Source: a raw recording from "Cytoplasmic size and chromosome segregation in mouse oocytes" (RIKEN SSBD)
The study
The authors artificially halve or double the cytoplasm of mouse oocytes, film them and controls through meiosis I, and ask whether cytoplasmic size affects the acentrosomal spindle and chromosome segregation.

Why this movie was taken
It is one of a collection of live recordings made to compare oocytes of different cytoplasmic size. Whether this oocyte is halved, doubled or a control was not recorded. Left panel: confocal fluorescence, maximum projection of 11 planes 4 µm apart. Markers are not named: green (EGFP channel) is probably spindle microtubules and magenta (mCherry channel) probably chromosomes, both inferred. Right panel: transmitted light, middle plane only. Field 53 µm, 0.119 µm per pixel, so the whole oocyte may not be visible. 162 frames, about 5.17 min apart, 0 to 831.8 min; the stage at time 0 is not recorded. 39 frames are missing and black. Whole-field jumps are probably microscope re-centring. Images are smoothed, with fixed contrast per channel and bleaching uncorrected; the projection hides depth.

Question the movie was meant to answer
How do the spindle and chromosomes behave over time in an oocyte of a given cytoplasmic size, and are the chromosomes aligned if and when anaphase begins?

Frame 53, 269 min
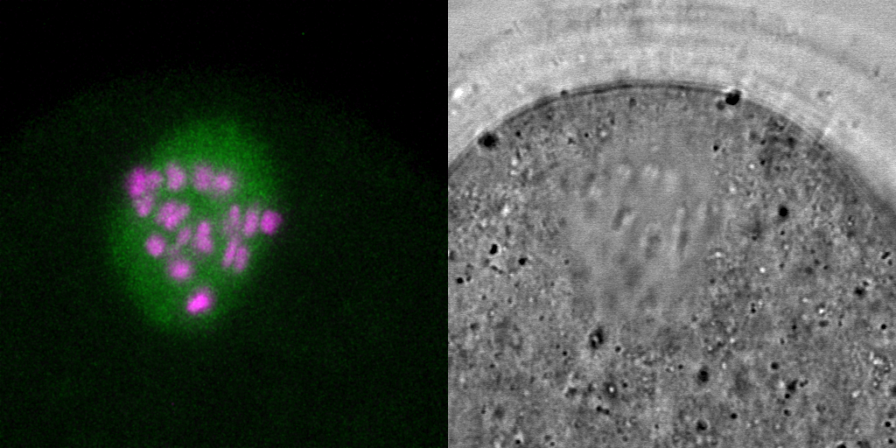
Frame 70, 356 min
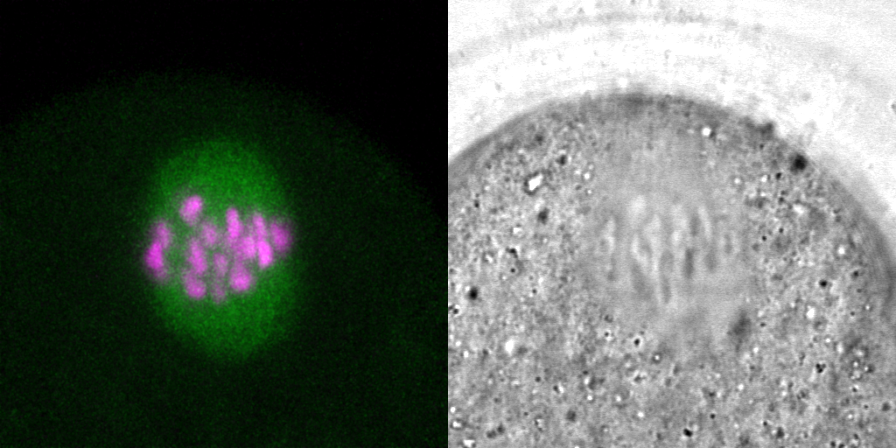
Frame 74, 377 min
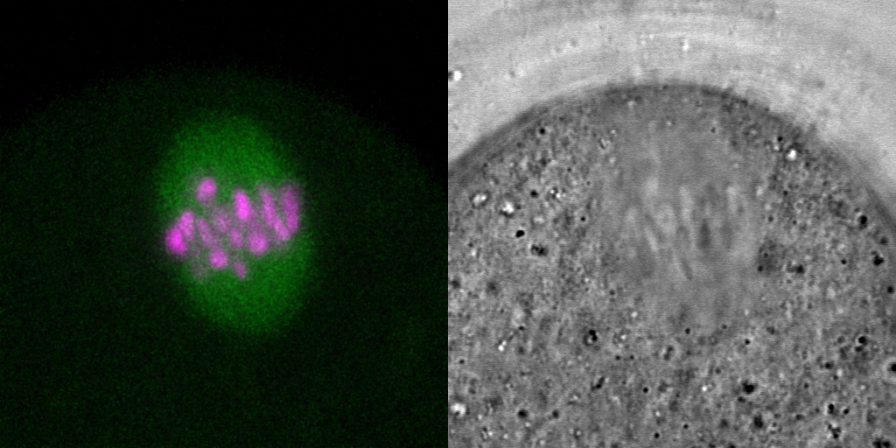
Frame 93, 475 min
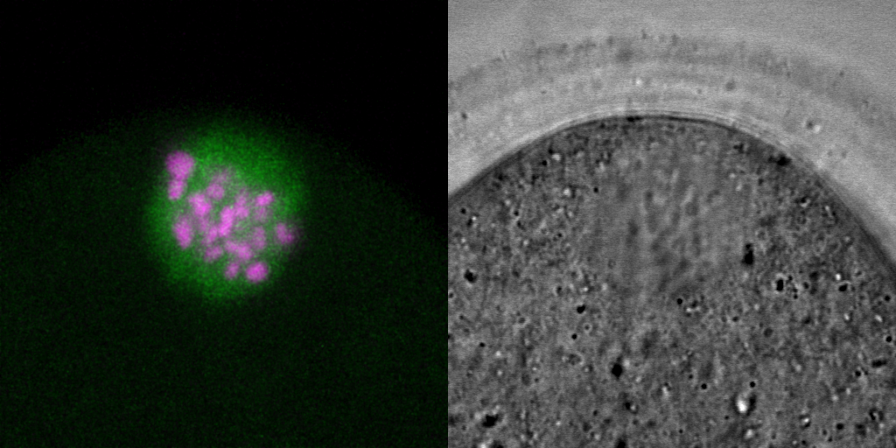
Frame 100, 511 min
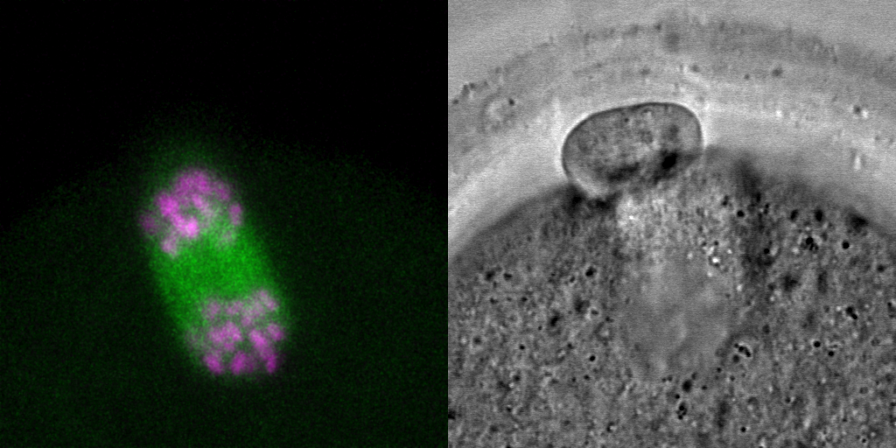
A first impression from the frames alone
The meiosis II spindle has about half the projected volume of the meiosis I spindle in nearly the same cytoplasm. Seen: the presumed microtubule mass is about 26 x 18 µm in late prometaphase I and about 20-23 x 13.5-15 µm in meiosis II. Treating both as ellipsoids (length x width squared), the second is about half the first. Inference: one polar body removes only a small part of the cytoplasm, so volume alone is unlikely to set this size. Two things do roughly halve at the division: the chromosome mass, and the microtubule material kept in the oocyte. This bears on the study's question, because one cell gives a comparison with cytoplasm almost fixed. Other causes include different meiosis II regulation, bleaching that shifts the visible edge, and tilt.

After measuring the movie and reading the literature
Second meiotic spindle is smaller than the first
In both mouse egg cells where the two could be compared, the spindle of the second meiotic division was narrower than that of the first and had about half to two thirds of its estimated volume; why is untested.

The test that would show what sets spindle size, changing one factor alone, cannot be run on these movies. What can be tested is whether the second spindle is smaller.

It is, in 2 of 2 oocytes where both spindles can be seen. In the main movie, width fell from 16.9 to 13.6 µm and estimated volume from 3777 to 2008 µm³. In L6, volume fell from 3341 to 1858 µm³. Volume ratios are 0.52-0.66 for main and 0.52-0.58 for L6 over five thresholds, but reach 0.69 if a different first-meiotic window is used in L6. "About half" is therefore the favourable end of 0.5-0.7.

The raw data are maximum projections of planes 4 µm apart. Simulation shows that strong tilt can lower apparent volume by about a quarter but barely changes width. Dimming a spindle does not shrink it, and an imposed shrinkage is recovered. L24, which never divides, is the key control. Its volume drifted to as little as 0.61 of an earlier value, so volume alone is weak evidence. Its squared width never fell below 0.77, while the two dividing oocytes fell to 0.57-0.67. The loss of width is the firm result.

The cause is untested. The first reader suggested that cytoplasm stayed almost fixed while chromosomes and retained microtubules halved. Cytoplasm: the fitted radius was unchanged in main and 1.6 µm lower in L6, but the fits are crude. Chromosomes: signal halved in main, but in L6 it had already dropped before anaphase, and in the L28 polar body it was 0.72 of its first-meiotic value. Microtubules: I first rejected inheritance because green around the L6 chromosomes almost vanished. With the midzone included, the oocyte kept about 43-45 % of the signal, so that rejection is withdrawn. Inheritance remains possible.

Against a chromosome-only account, L24 lost about 30 % of its spindle volume with no loss of chromosome signal. Published factors that change between the divisions, such as TPX2, HSET and Prc1, affect spindle length or shape. I favour several causes together, at about 50 %.

The direction is known. PMC2556383 gives 23 µm for second-meiotic spindles and checks µm classical for the first; PMC4728387 gives 30.5 and 36.2 µm. What is left as new is a same-cell width and volume ratio in two oocytes. Ten title-and-abstract searches did not find it, which is a weak test, and the source paper's full text was not available. This is a sound measurement of an expected difference.

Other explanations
Rough probabilities as the main cause; with the mixed cause at 50 % they sum to 100 %.

1. Halved chromatin alone (18 %). For: main V and chromosome signal fall together. Against: L24 drift. L6 chromosome signal already fell from 4276 to 2971 within MI, then to 1904, a ratio of 0.45 or 0.64 depending on the window, so it is not a clean DNA measure. In L28 the polar-body signal was about 2500 against 3479 in MI (0.72), not half. The polar-body spindle, 1100-1800 µm³ in most frames, ranged from 873 to 1788 in the printed edge-free frames; it is limited by its small cell and compared with other cells' MII spindles.

2. MII regulators alone (14 %). For: published MII length 23 µm against a classical MI size of 36 µm. Against: not tested here.

3. Inherited microtubule material (10 %). My first reading rejected this; that was wrong. Counting only green around the chromosomes, L6 fell to about 2,600 and then rose to about 60,000. Including the midzone, the oocyte side kept about 44,000 of 100,000; the whole spindle was about 110,000 in MI and 66,000-81,000 in MII. Material is roughly halved and then partly regained. Whether this sets size is untested.

4. Slow drift (4 %). Can explain much of V, not the width loss.

5. Tilt or projection (2 %). Can lower V, not W.

6. Bleaching or threshold (1 %). Tested, not supported.

7. Cytoplasm loss (1 %). Main shows no resolved change. L6 radius was 1.6 µm lower (about 14 % in volume if taken literally), within fit uncertainty.

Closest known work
NEAREST: PMC2556383 (passages opened). Control mouse MII spindles 23±2 µm; 36±5 µm described as "a classical meiosis I spindle size". Same: MII smaller. Differs: length only, not the same cells.

- PMC4728387 (passages opened): mouse MI 36.23±4.99, MII 30.50±4.91 µm; cytoplasmic components, not the nucleus, set spindle size between mouse and pig. Differs: no same-cell volume.
- PMC7253481 (passages opened): MII spindles re-form fast with a different length/width ratio; MII cytoplasm has more Prc1. No volume ratio in the passages read.
- PMC5797964 (passages opened): HSET increases through MI; its overexpression narrows MI spindles.
- PMC12800424 (passages opened): DNA-to-cytoplasm balance in mouse embryos; no passage on spindle size found.

LEFT AS NEW: only the same-cell width and volume ratio, in two oocytes.

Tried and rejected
- My own rejection of inherited microtubule material: withdrawn after counting the midzone. Before frame 99 in L6 the waist finder stopped at its search limit (0.25), so those splits are not used.
- Bleaching and threshold: tested, not supported.
- Tilt and coarse planes: simulated; they affect L and V more than W.
- Drift without division: L24 window pairs give V down to 0.61 and W² down to 0.77.
- Main oocyte-side green around the chromosomes (28,500 rising to 67,500): partly a matter of how much midzone the mask includes, so not used as evidence of rebuilding.
- Spindle size against oocyte size across movies: L24 and L28 fit similar radii but differ up to twofold in V; size classes unknown, no claim made.
- L28 oocyte MII spindle: only early assembly, V 240-672.
- Integrated green in a maximum projection (main ratio 0.63) is not a true sum.
- A check failed on a missing module.

